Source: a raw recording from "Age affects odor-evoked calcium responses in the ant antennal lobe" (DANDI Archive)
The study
The authors image calcium in the antennal lobe of living clonal raider ants (Ooceraea biroi) aged about two weeks (nurse-like) or two months (forager-like), giving five general odorants, two alarm pheromones or paraffin oil solvent, with odours at 3% or 48%, to test whether odour coding differs with age.

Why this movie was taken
It is one recording of many, not chosen for what it shows. A 15-day-old clonal line B worker (ie1-DsRed, ObirOrco-QF2, 15xQUAS-GCaMP6s) gets 3% propionic acid, triggered from 2.4 to 7.4 s. GCaMP6s reports calcium in Orco-positive olfactory sensory axons in the glomeruli. Two-photon, right antennal lobe; up is lateral, right anterior, though the picture may be rotated or mirrored. Top row: mean of 4 planes 25-70 µm deep; bottom: 4 planes 85-130 µm deep; glomeruli elsewhere are missed. Left: fluorescence, contrast set per row. Right: dF/F against the first 3 volumes (dark grey none, brighter a rise, black a fall). 40 volumes, 1.21 s apart, 0-47.18 s; 0.385 µm per pixel. Planes are aligned in x and y only: depth motion can give flicker or lobe-wide mottling, and bleaching slow dimming.

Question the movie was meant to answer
Does calcium in the glomeruli change around the odour, and if so where, when and for how long?

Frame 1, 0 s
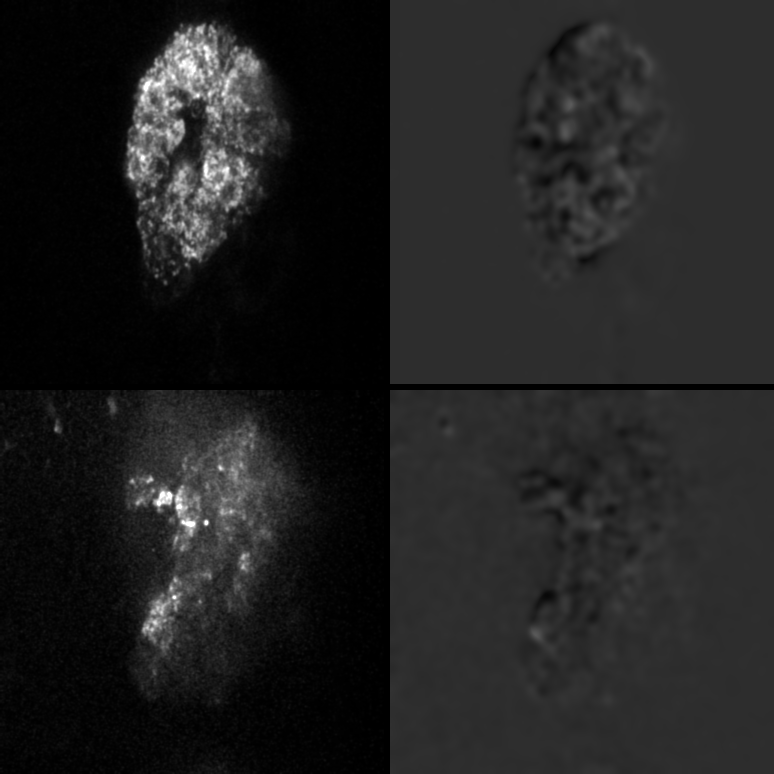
The right antennal lobe is at rest here, its olfactory sensory axons waiting for odour. Each sensory neuron in the antenna sends an axon to this lobe. In insects generally, neurons sharing a receptor converge on one glomerulus, where they synapse onto projection neurons and local interneurons. Orco is the co-receptor that odorant receptors need to form an odour-gated channel. When the channels open, spikes reach the terminals, calcium enters and GCaMP6s brightens, so the movie reads the input to the lobe rather than its output.

In the shallow planes, densely packed axon terminals form rounded glomerular territories around an unlabelled core, probably neurites or tracts without Orco axons. Deeper, labelled terminals form a few bright clusters in a dimmer lobe, partly because light is lost with depth. This resting brightness reflects axon density and reporter expression as well as calcium.

No glomerulus stands out as active: dF/F shows only fine, mixed light and dark mottling, as expected from noise and slight movement in a volume that belongs to its own baseline.

Propionic acid at 3% is a demanding test. In flies, many acids act largely through ionotropic receptors that do not need Orco, so these axons might respond in few glomeruli or none.

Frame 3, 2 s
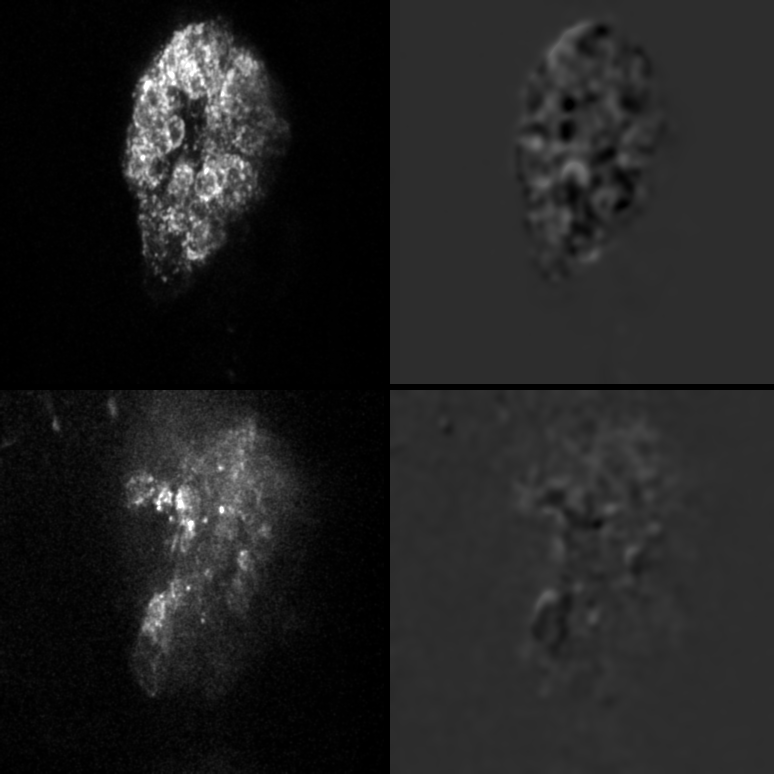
The sensory axons still show no convincing calcium response, but the lobe has shifted in depth, probably because body movement or haemolymph pumping displaced the brain. In the shallow planes several glomeruli beside the unlabelled core now appear as distinct rings, with a bright rim of terminals around a dimmer centre. One cluster in the deep planes likewise shows a clearer rim. The rings fit the arrangement in honeybees, where sensory axons end mainly in a glomerulus's outer layer and leave the centre to other neurites, so a slightly different cut through the same glomeruli would expose them.

dF/F supports movement over activity: crescents of rise sit beside dark falls across the lobe, including one at a glomerular edge that was dark a volume earlier. Calcium entering active terminals should instead fill whole glomeruli. The odour trigger has only just begun, and this volume still belongs to the baseline, so it does not yet test propionic acid.

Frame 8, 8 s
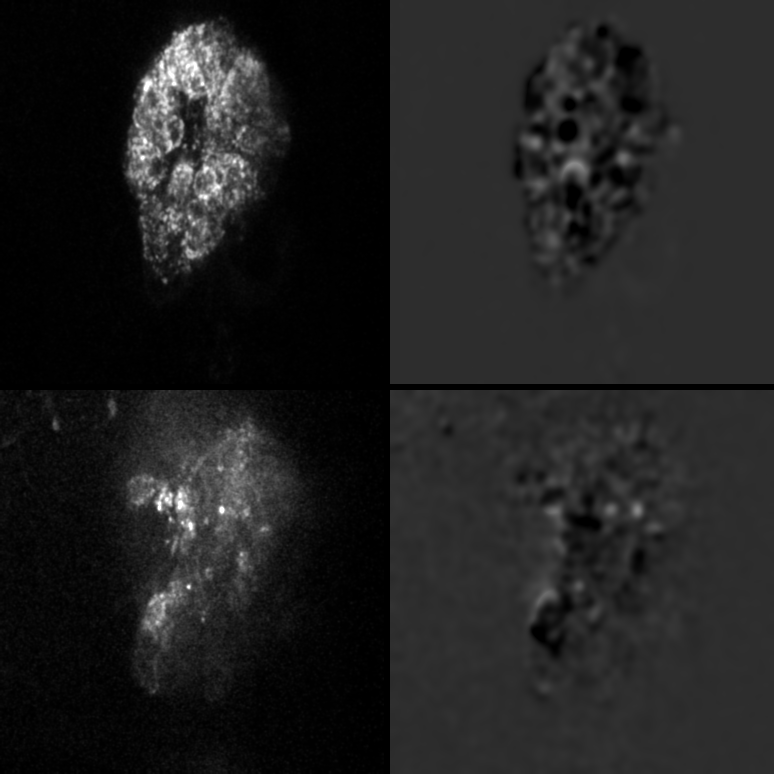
The sensory axons pass through the odour window without a calcium rise that fills a glomerulus, but as it closes their signal starts to fall. The shallow lobe stays within about 3% of its starting brightness until 6 s, dips at 7 s, and by 8 s is about 7% below its level early in the odour; the deep lobe falls by a similar amount. Resting GCaMP brightness includes calcium from spontaneous firing, so inhibition of these axons can show as dimming. Bleaching should begin with illumination, not 6 to 7 s later, although one early dip does not settle it.

The lobe has stayed near the depth it jumped to at 2 s, because glomerular outlines hardly change from 2 to 8 s. The sharpest contrasts, an arch and round falls beside the unlabelled core and a crescent on one deep cluster, appeared with that jump and keep their places. They are mainly its imprint, left because the baseline mixes both depths. A faint lift in part of the deep lobe, present since 2 s, fades by 8 s.

A compact spot in the deep planes begins to brighten at about 6 s and has nearly doubled by 8 s. It is much smaller than a glomerulus, so a few terminals or one axon varicosity may be gaining calcium.

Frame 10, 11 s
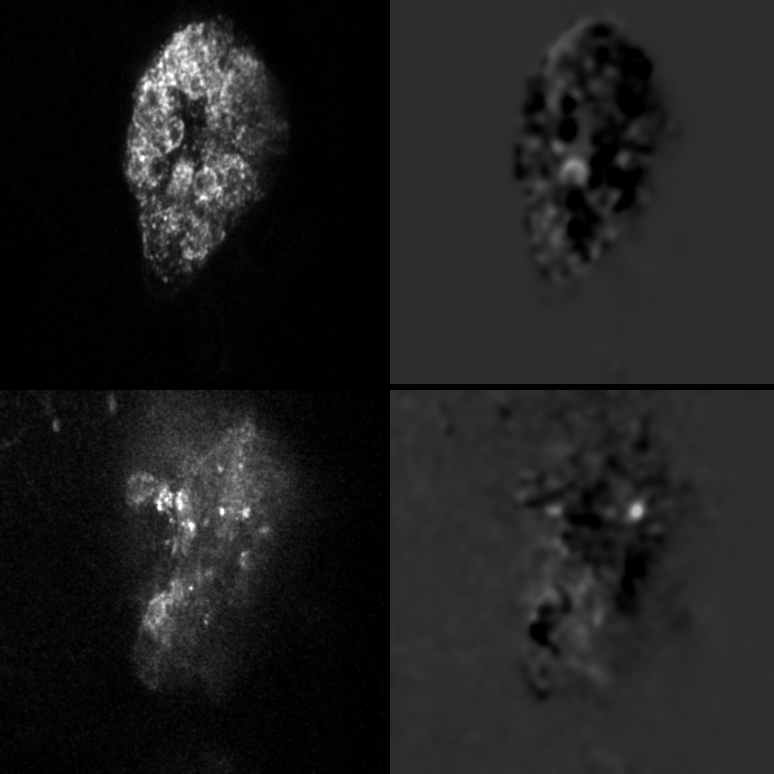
The sensory axons keep losing signal after the odour ends, and the loss now looks physiological rather than mechanical. By 11 s the shallow lobe is about 13% below its level early in the odour and the deep lobe about 9%, yet the glomerular outlines match those at 2 s closely. Tissue slipping through the planes should redraw those outlines. Falls deepen and merge most along one flank, where the loss is about 20%, against about 11% on the opposite flank.

A drop in spontaneous firing would lower terminal calcium this way. In flies, some odours reduce the constitutive activity of odorant receptors and lower both firing and GCaMP signal in the glomeruli [PMC5676773]. Local interneurons can also inhibit sensory terminals through GABA-B receptors [PMC6416470], and could be driven by acid-sensing glomeruli this reporter does not label. The movie does not separate these.

The strongest rise is still the compact deep spot, now close to three times its starting brightness and about 5 µm across. It climbs while the tissue around it dims at a steady depth, so local calcium in a few terminals or a varicosity is likelier than a change of focus. The arch beside the core is weaker than during the odour and does not fill its glomerulus.

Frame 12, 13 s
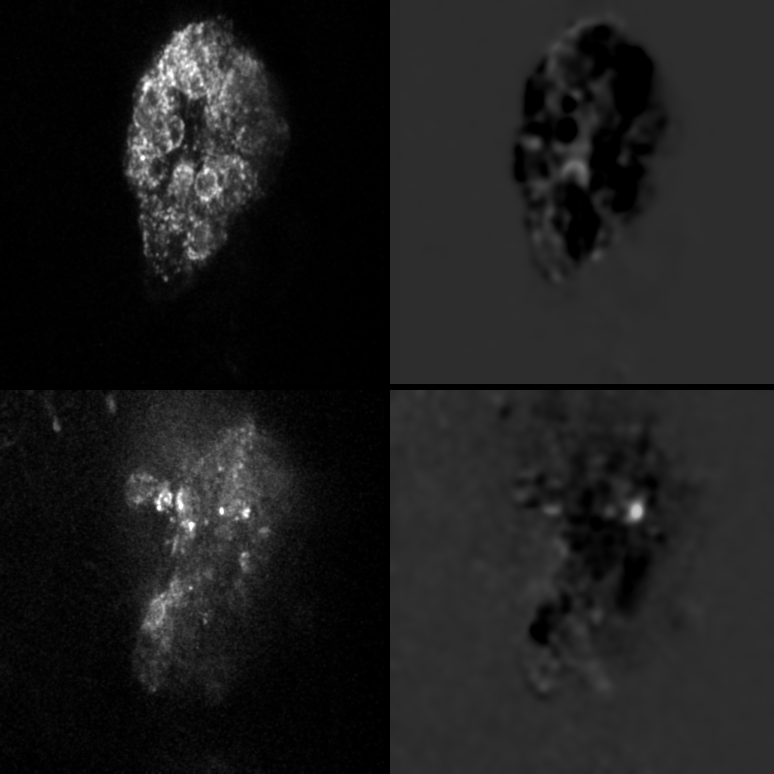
The sensory axons reach a broad low in signal about 6 s after the trigger ended. By 13 s the shallow lobe is about 21% below its level early in the odour and the deep lobe about 14%. Falls that had favoured one flank now spread over the opposite one too, where the loss is about 20%. Glomerular outlines still match those at 2 s, including the clear ring beside the core, so lowered calcium in many glomeruli together explains this better than a changed optical section. Such breadth suits lateral inhibition reaching many glomeruli, or an odour that suppresses many receptors at once. Acid entering the axons is another possibility, because GCaMP dims when the cytosol acidifies. Bleaching could add a little, but would not hold off until the odour ends and then remove a fifth of the signal in about 6 s.

The arch beside the core persists as a rim without filling its glomerulus, as expected of the imprint from the jump at 2 s. In the deep lobe the diffuse lift still present at 11 s and a cluster's bright crescent largely fade. The compact spot levels off at a little over three times its starting brightness, while everything around it is dimmer.

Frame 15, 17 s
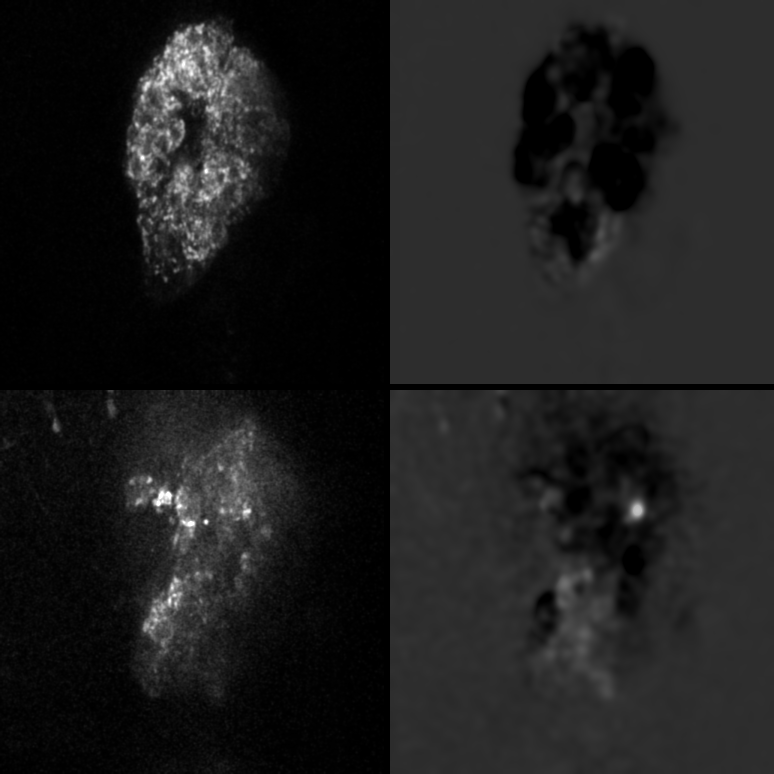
The lobe jumps between 16 and 17 s, and the new view shows that the sensory axons really are dimmer. At 17 s the ring of terminals beside the core blurs into coarse texture, and the anatomy matches that at 0 to 1 s better than anything since 2 s, so the lobe has returned close to its starting depth. Seen there, the shallow lobe is about 22% dimmer than before the odour, and rounded patches the size of single glomeruli are dark on both flanks. The arch left by the first jump vanishes in the same volume. Displacement made the arch, but a matched section leaves it little part in the falls. Lowered terminal calcium, steady since about 13 s, is the likelier cause.

The jump also tests the compact deep spot. A bright point beside it loses about a quarter of its brightness as the depth changes and returns to its level at 0 s, whereas the spot stays close to three times its starting level. The spot therefore probably carries a sustained local calcium rise rather than a structure brought into focus.

A weak, diffuse rise appears at 17 s through the end of the deep lobe away from the bright clusters. It crosses territories and arrives with the jump, so displaced tissue is likely.

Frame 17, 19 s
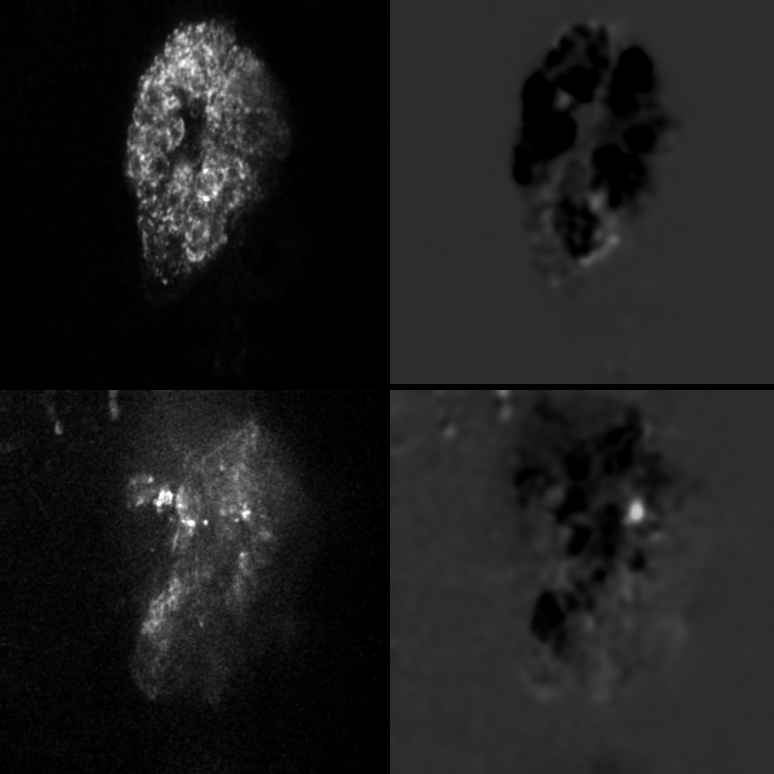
The sensory axons stay about 20% below their starting signal in the shallow lobe, 11 to 12 s after the trigger ended, while the lobe makes another brief movement. At 18 s it is still near its starting depth, the glomerulus-sized falls on both flanks are unchanged, and the diffuse deep rise seen at 17 s has already weakened. A change that brief and that indifferent to glomerular borders fits displaced tissue.

Between 18 and 19 s ring-like glomerular outlines reappear in the shallow lobe. In the deep lobe one elongated fall shrinks to a small patch with faint rises nearby, as falls spread through the centre and fill a cluster on the opposite flank. Labelled strands outside the lobe also change, so the whole preparation has moved. The regrouping of the finer falls in this volume is therefore mechanical, but the overall loss of signal is no larger or smaller than before the movement. That separation, changing pattern with constant depth of loss, supports a sustained fall in terminal calcium beneath the motion.

The compact deep spot holds at nearly three times its starting brightness through this movement as well.

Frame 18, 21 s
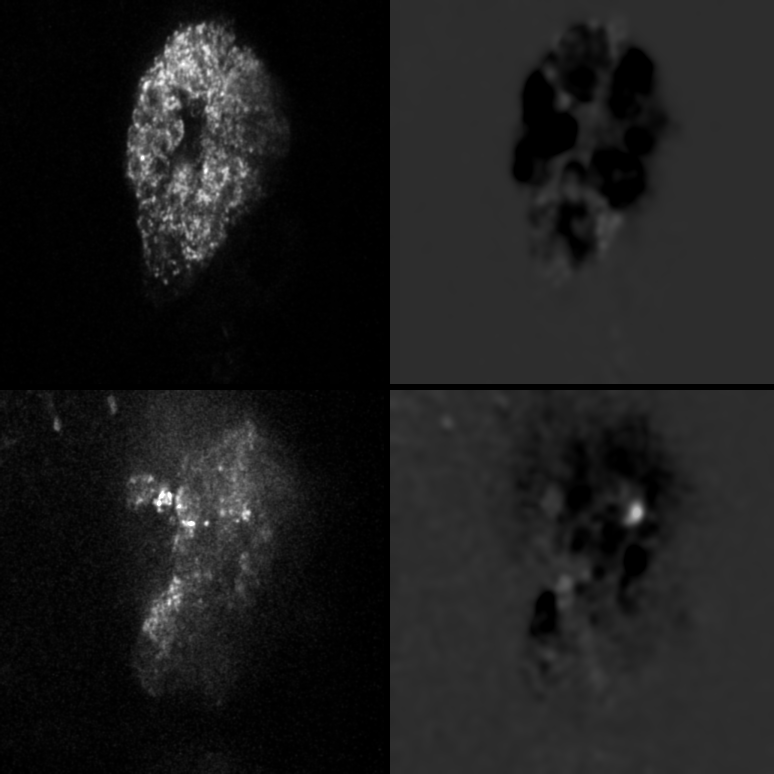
The lobe moves back towards its starting depth, and its sensory axons remain about 20% dimmer there, 13 s after the trigger ended. In the deep lobe the elongated fall that had shrunk at 19 s expands again, while the falling cluster on the opposite flank narrows and the central falls break up. Labelled strands outside the lobe lose their rise and a shallow ring of terminals blurs in the same interval. Such coordinated reversal suits tissue rocking through the focal planes.

The glomerulus-sized falls on both shallow flanks are different, because they return with almost the same outline as at 17 and 18 s. With the anatomy matching the first second of the recording closely, a depth offset is a poor explanation for them. They grew after 7 s instead of from the first illumination, so bleaching alone fits poorly too. Lowered calcium in these terminals, through suppressed firing or presynaptic inhibition, remains the best reading, and it has now outlasted the odour by more than twice the odour's own length.

The compact deep spot dims somewhat but stays put, still well over twice its starting brightness.

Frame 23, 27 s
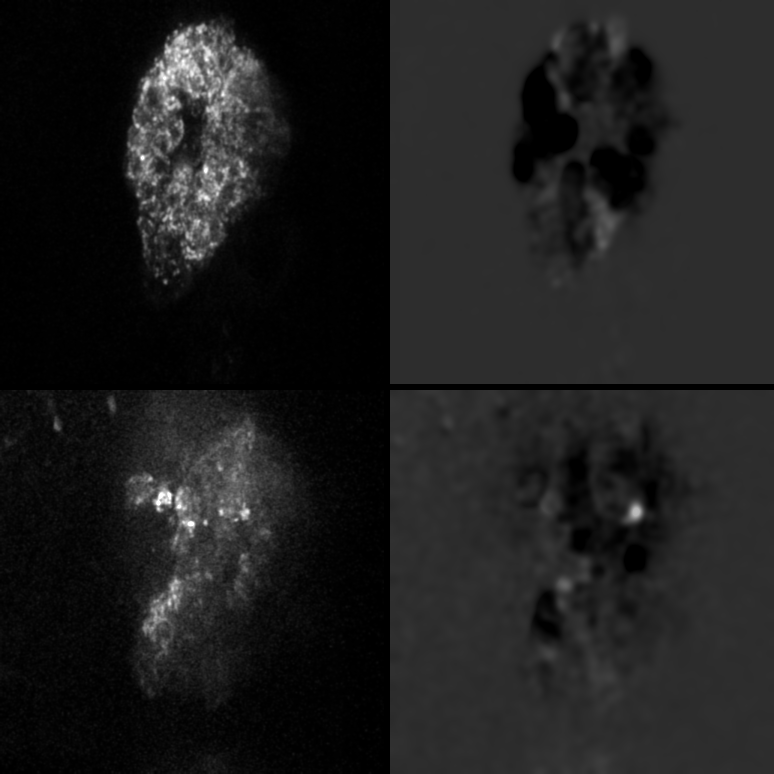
The sensory axons on one side of the lobe begin to recover, 14 to 20 s after the trigger ended. The loss along one shallow flank eases from about 27% to 21%, mostly from 24 s, while the opposite flank stays about 21% down. The lobe remains near its starting depth throughout, with the coarse terminal texture little changed, so recovering calcium explains this better than drift. Bleached reporter would not brighten again this way. Unequal recovery suggests that groups of sensory neurons, or the interneurons acting on them, regain their resting activity at different rates.

A shallow rise strengthens along the edge of a persistent fall, as a band rather than a whole glomerulus. It grows late and gradually without odour timing; small sideways displacement of terminals may explain it, though local calcium is possible.

The deep lobe stays about 12% below its start. A faint, diffuse rise at its far end appears around 22 s and largely fades by 27 s. The compact deep spot holds near two and a half times its starting brightness.

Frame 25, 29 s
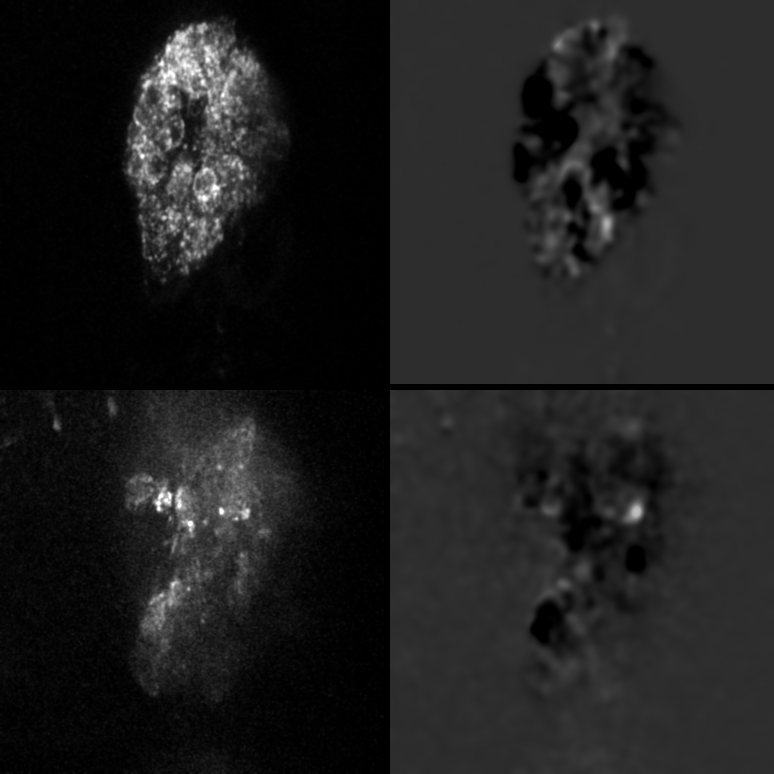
The lobe moves again, mostly between 28 and 29 s, while the sensory axons continue their uneven recovery about 22 s after the trigger ended. In the shallow planes coarse terminal texture resolves into sharp glomerular outlines, including a clear ring and a neighbouring oval at one end of the unlabelled core. The weak elongated fall there splits into small dark pieces edged by rises, and the arch beside the core returns as the lobe leaves its starting depth. The arch therefore follows position. Active terminals should brighten a glomerulus on its existing outline, not redraw several together.

One shallow flank is now only about 15% down, against 23% on the other. Because the depth is changing these values are less secure than those from 21 to 27 s, but they continue the same recovery.

The deep lobe moves in the same interval: a cluster of terminals blurs as its fall darkens into a compact patch. The shallow band of rise shrinks to a small bright streak, probably terminals entering focus, though local calcium is possible. The compact deep spot holds through this shift too, while the bright point beside it regains brightness with the change of depth.

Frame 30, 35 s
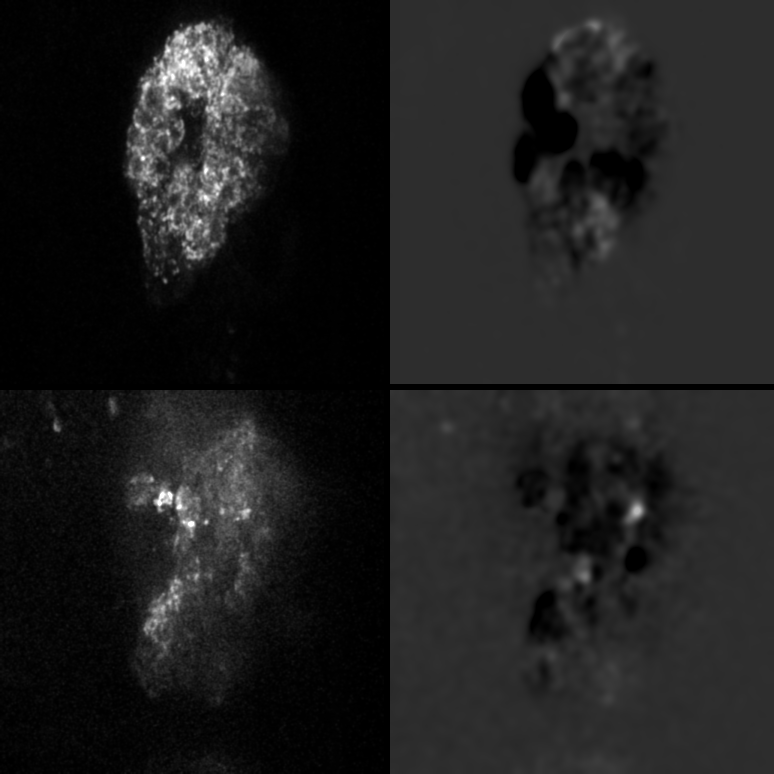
The sensory axons have regained about half of what they lost, as a second return to the starting depth now shows. From 30 to 34 s the lobe holds a steady position, with glomerular rings beside the core visible throughout. Between 34 and 35 s those rings blur into coarse texture, closely resembling the anatomy at 17 s and at the start. At that same depth the shallow lobe was about 22% below its starting signal at 17 s, and is about 10% below it at 35 s. Neither bleaching nor a depth offset should give that reversal, so terminal calcium probably fell after the odour and is returning.

Recovery remains uneven. One flank is about 13% down, whereas rounded, glomerulus-sized falls on the opposite flank keep nearly their full loss, about 19%. Those glomeruli may be under longer inhibition, with some bleaching added.

The shallow streak broadens into a band by 31 s, then becomes a mottled patch near glomerulus size at 35 s. Because it changes as the rings blur, newly exposed terminals are likelier than late odour input, though local calcium remains possible. A small deep central rise also strengthens at 35 s. The compact spot persists, still over twice its starting brightness.

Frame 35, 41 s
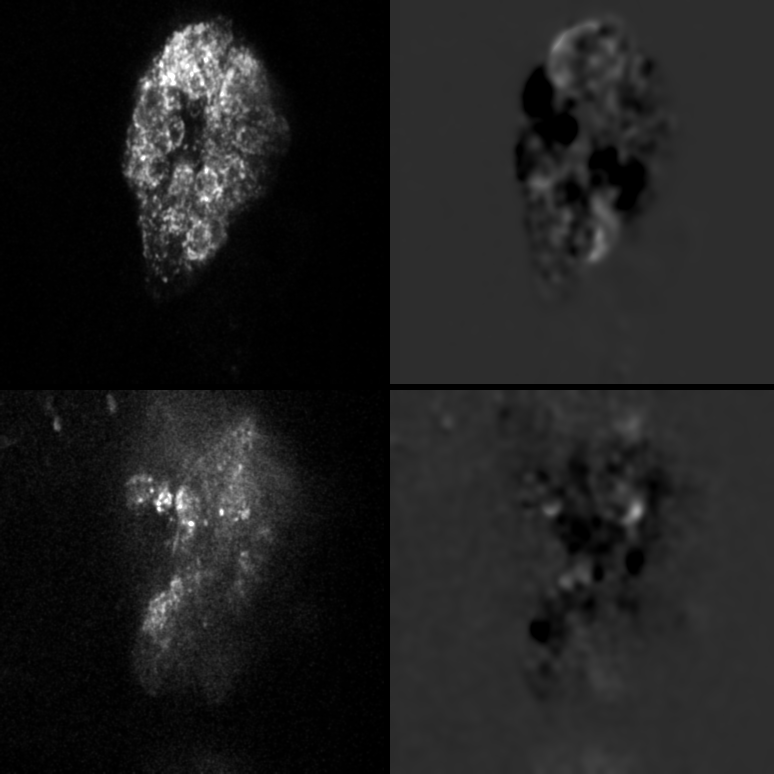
The sensory axons hold their partial recovery, about 10% below the starting signal in the shallow lobe, 28 to 34 s after the trigger ended. The lobe keeps near its starting depth until about 39 s, then rocks away. In the deep planes the elongated fall contracts to a compact patch at 40 s, as it did at 29 s. By 41 s glomerular rings have sharpened beside the shallow core, and the smooth falls have broken into smaller pieces.

This movement tests the shallow patch that had approached glomerulus size. It becomes a crescent along one edge of a newly clear ring of terminals, so displaced terminals explain it better than odour input to that glomerulus.

One of the rounded falls thins to a strip with the movement, so position shapes its edge. The others stay dark at both depths, and their flank remains nearly 20% down while the opposite one has recovered to about 9%. Slow release from inhibition in those glomeruli is likely, perhaps with some bleaching. The compact deep spot is now about twice its starting brightness, fading slowly from its level of over three times at 13 s, as a decaying calcium signal might.

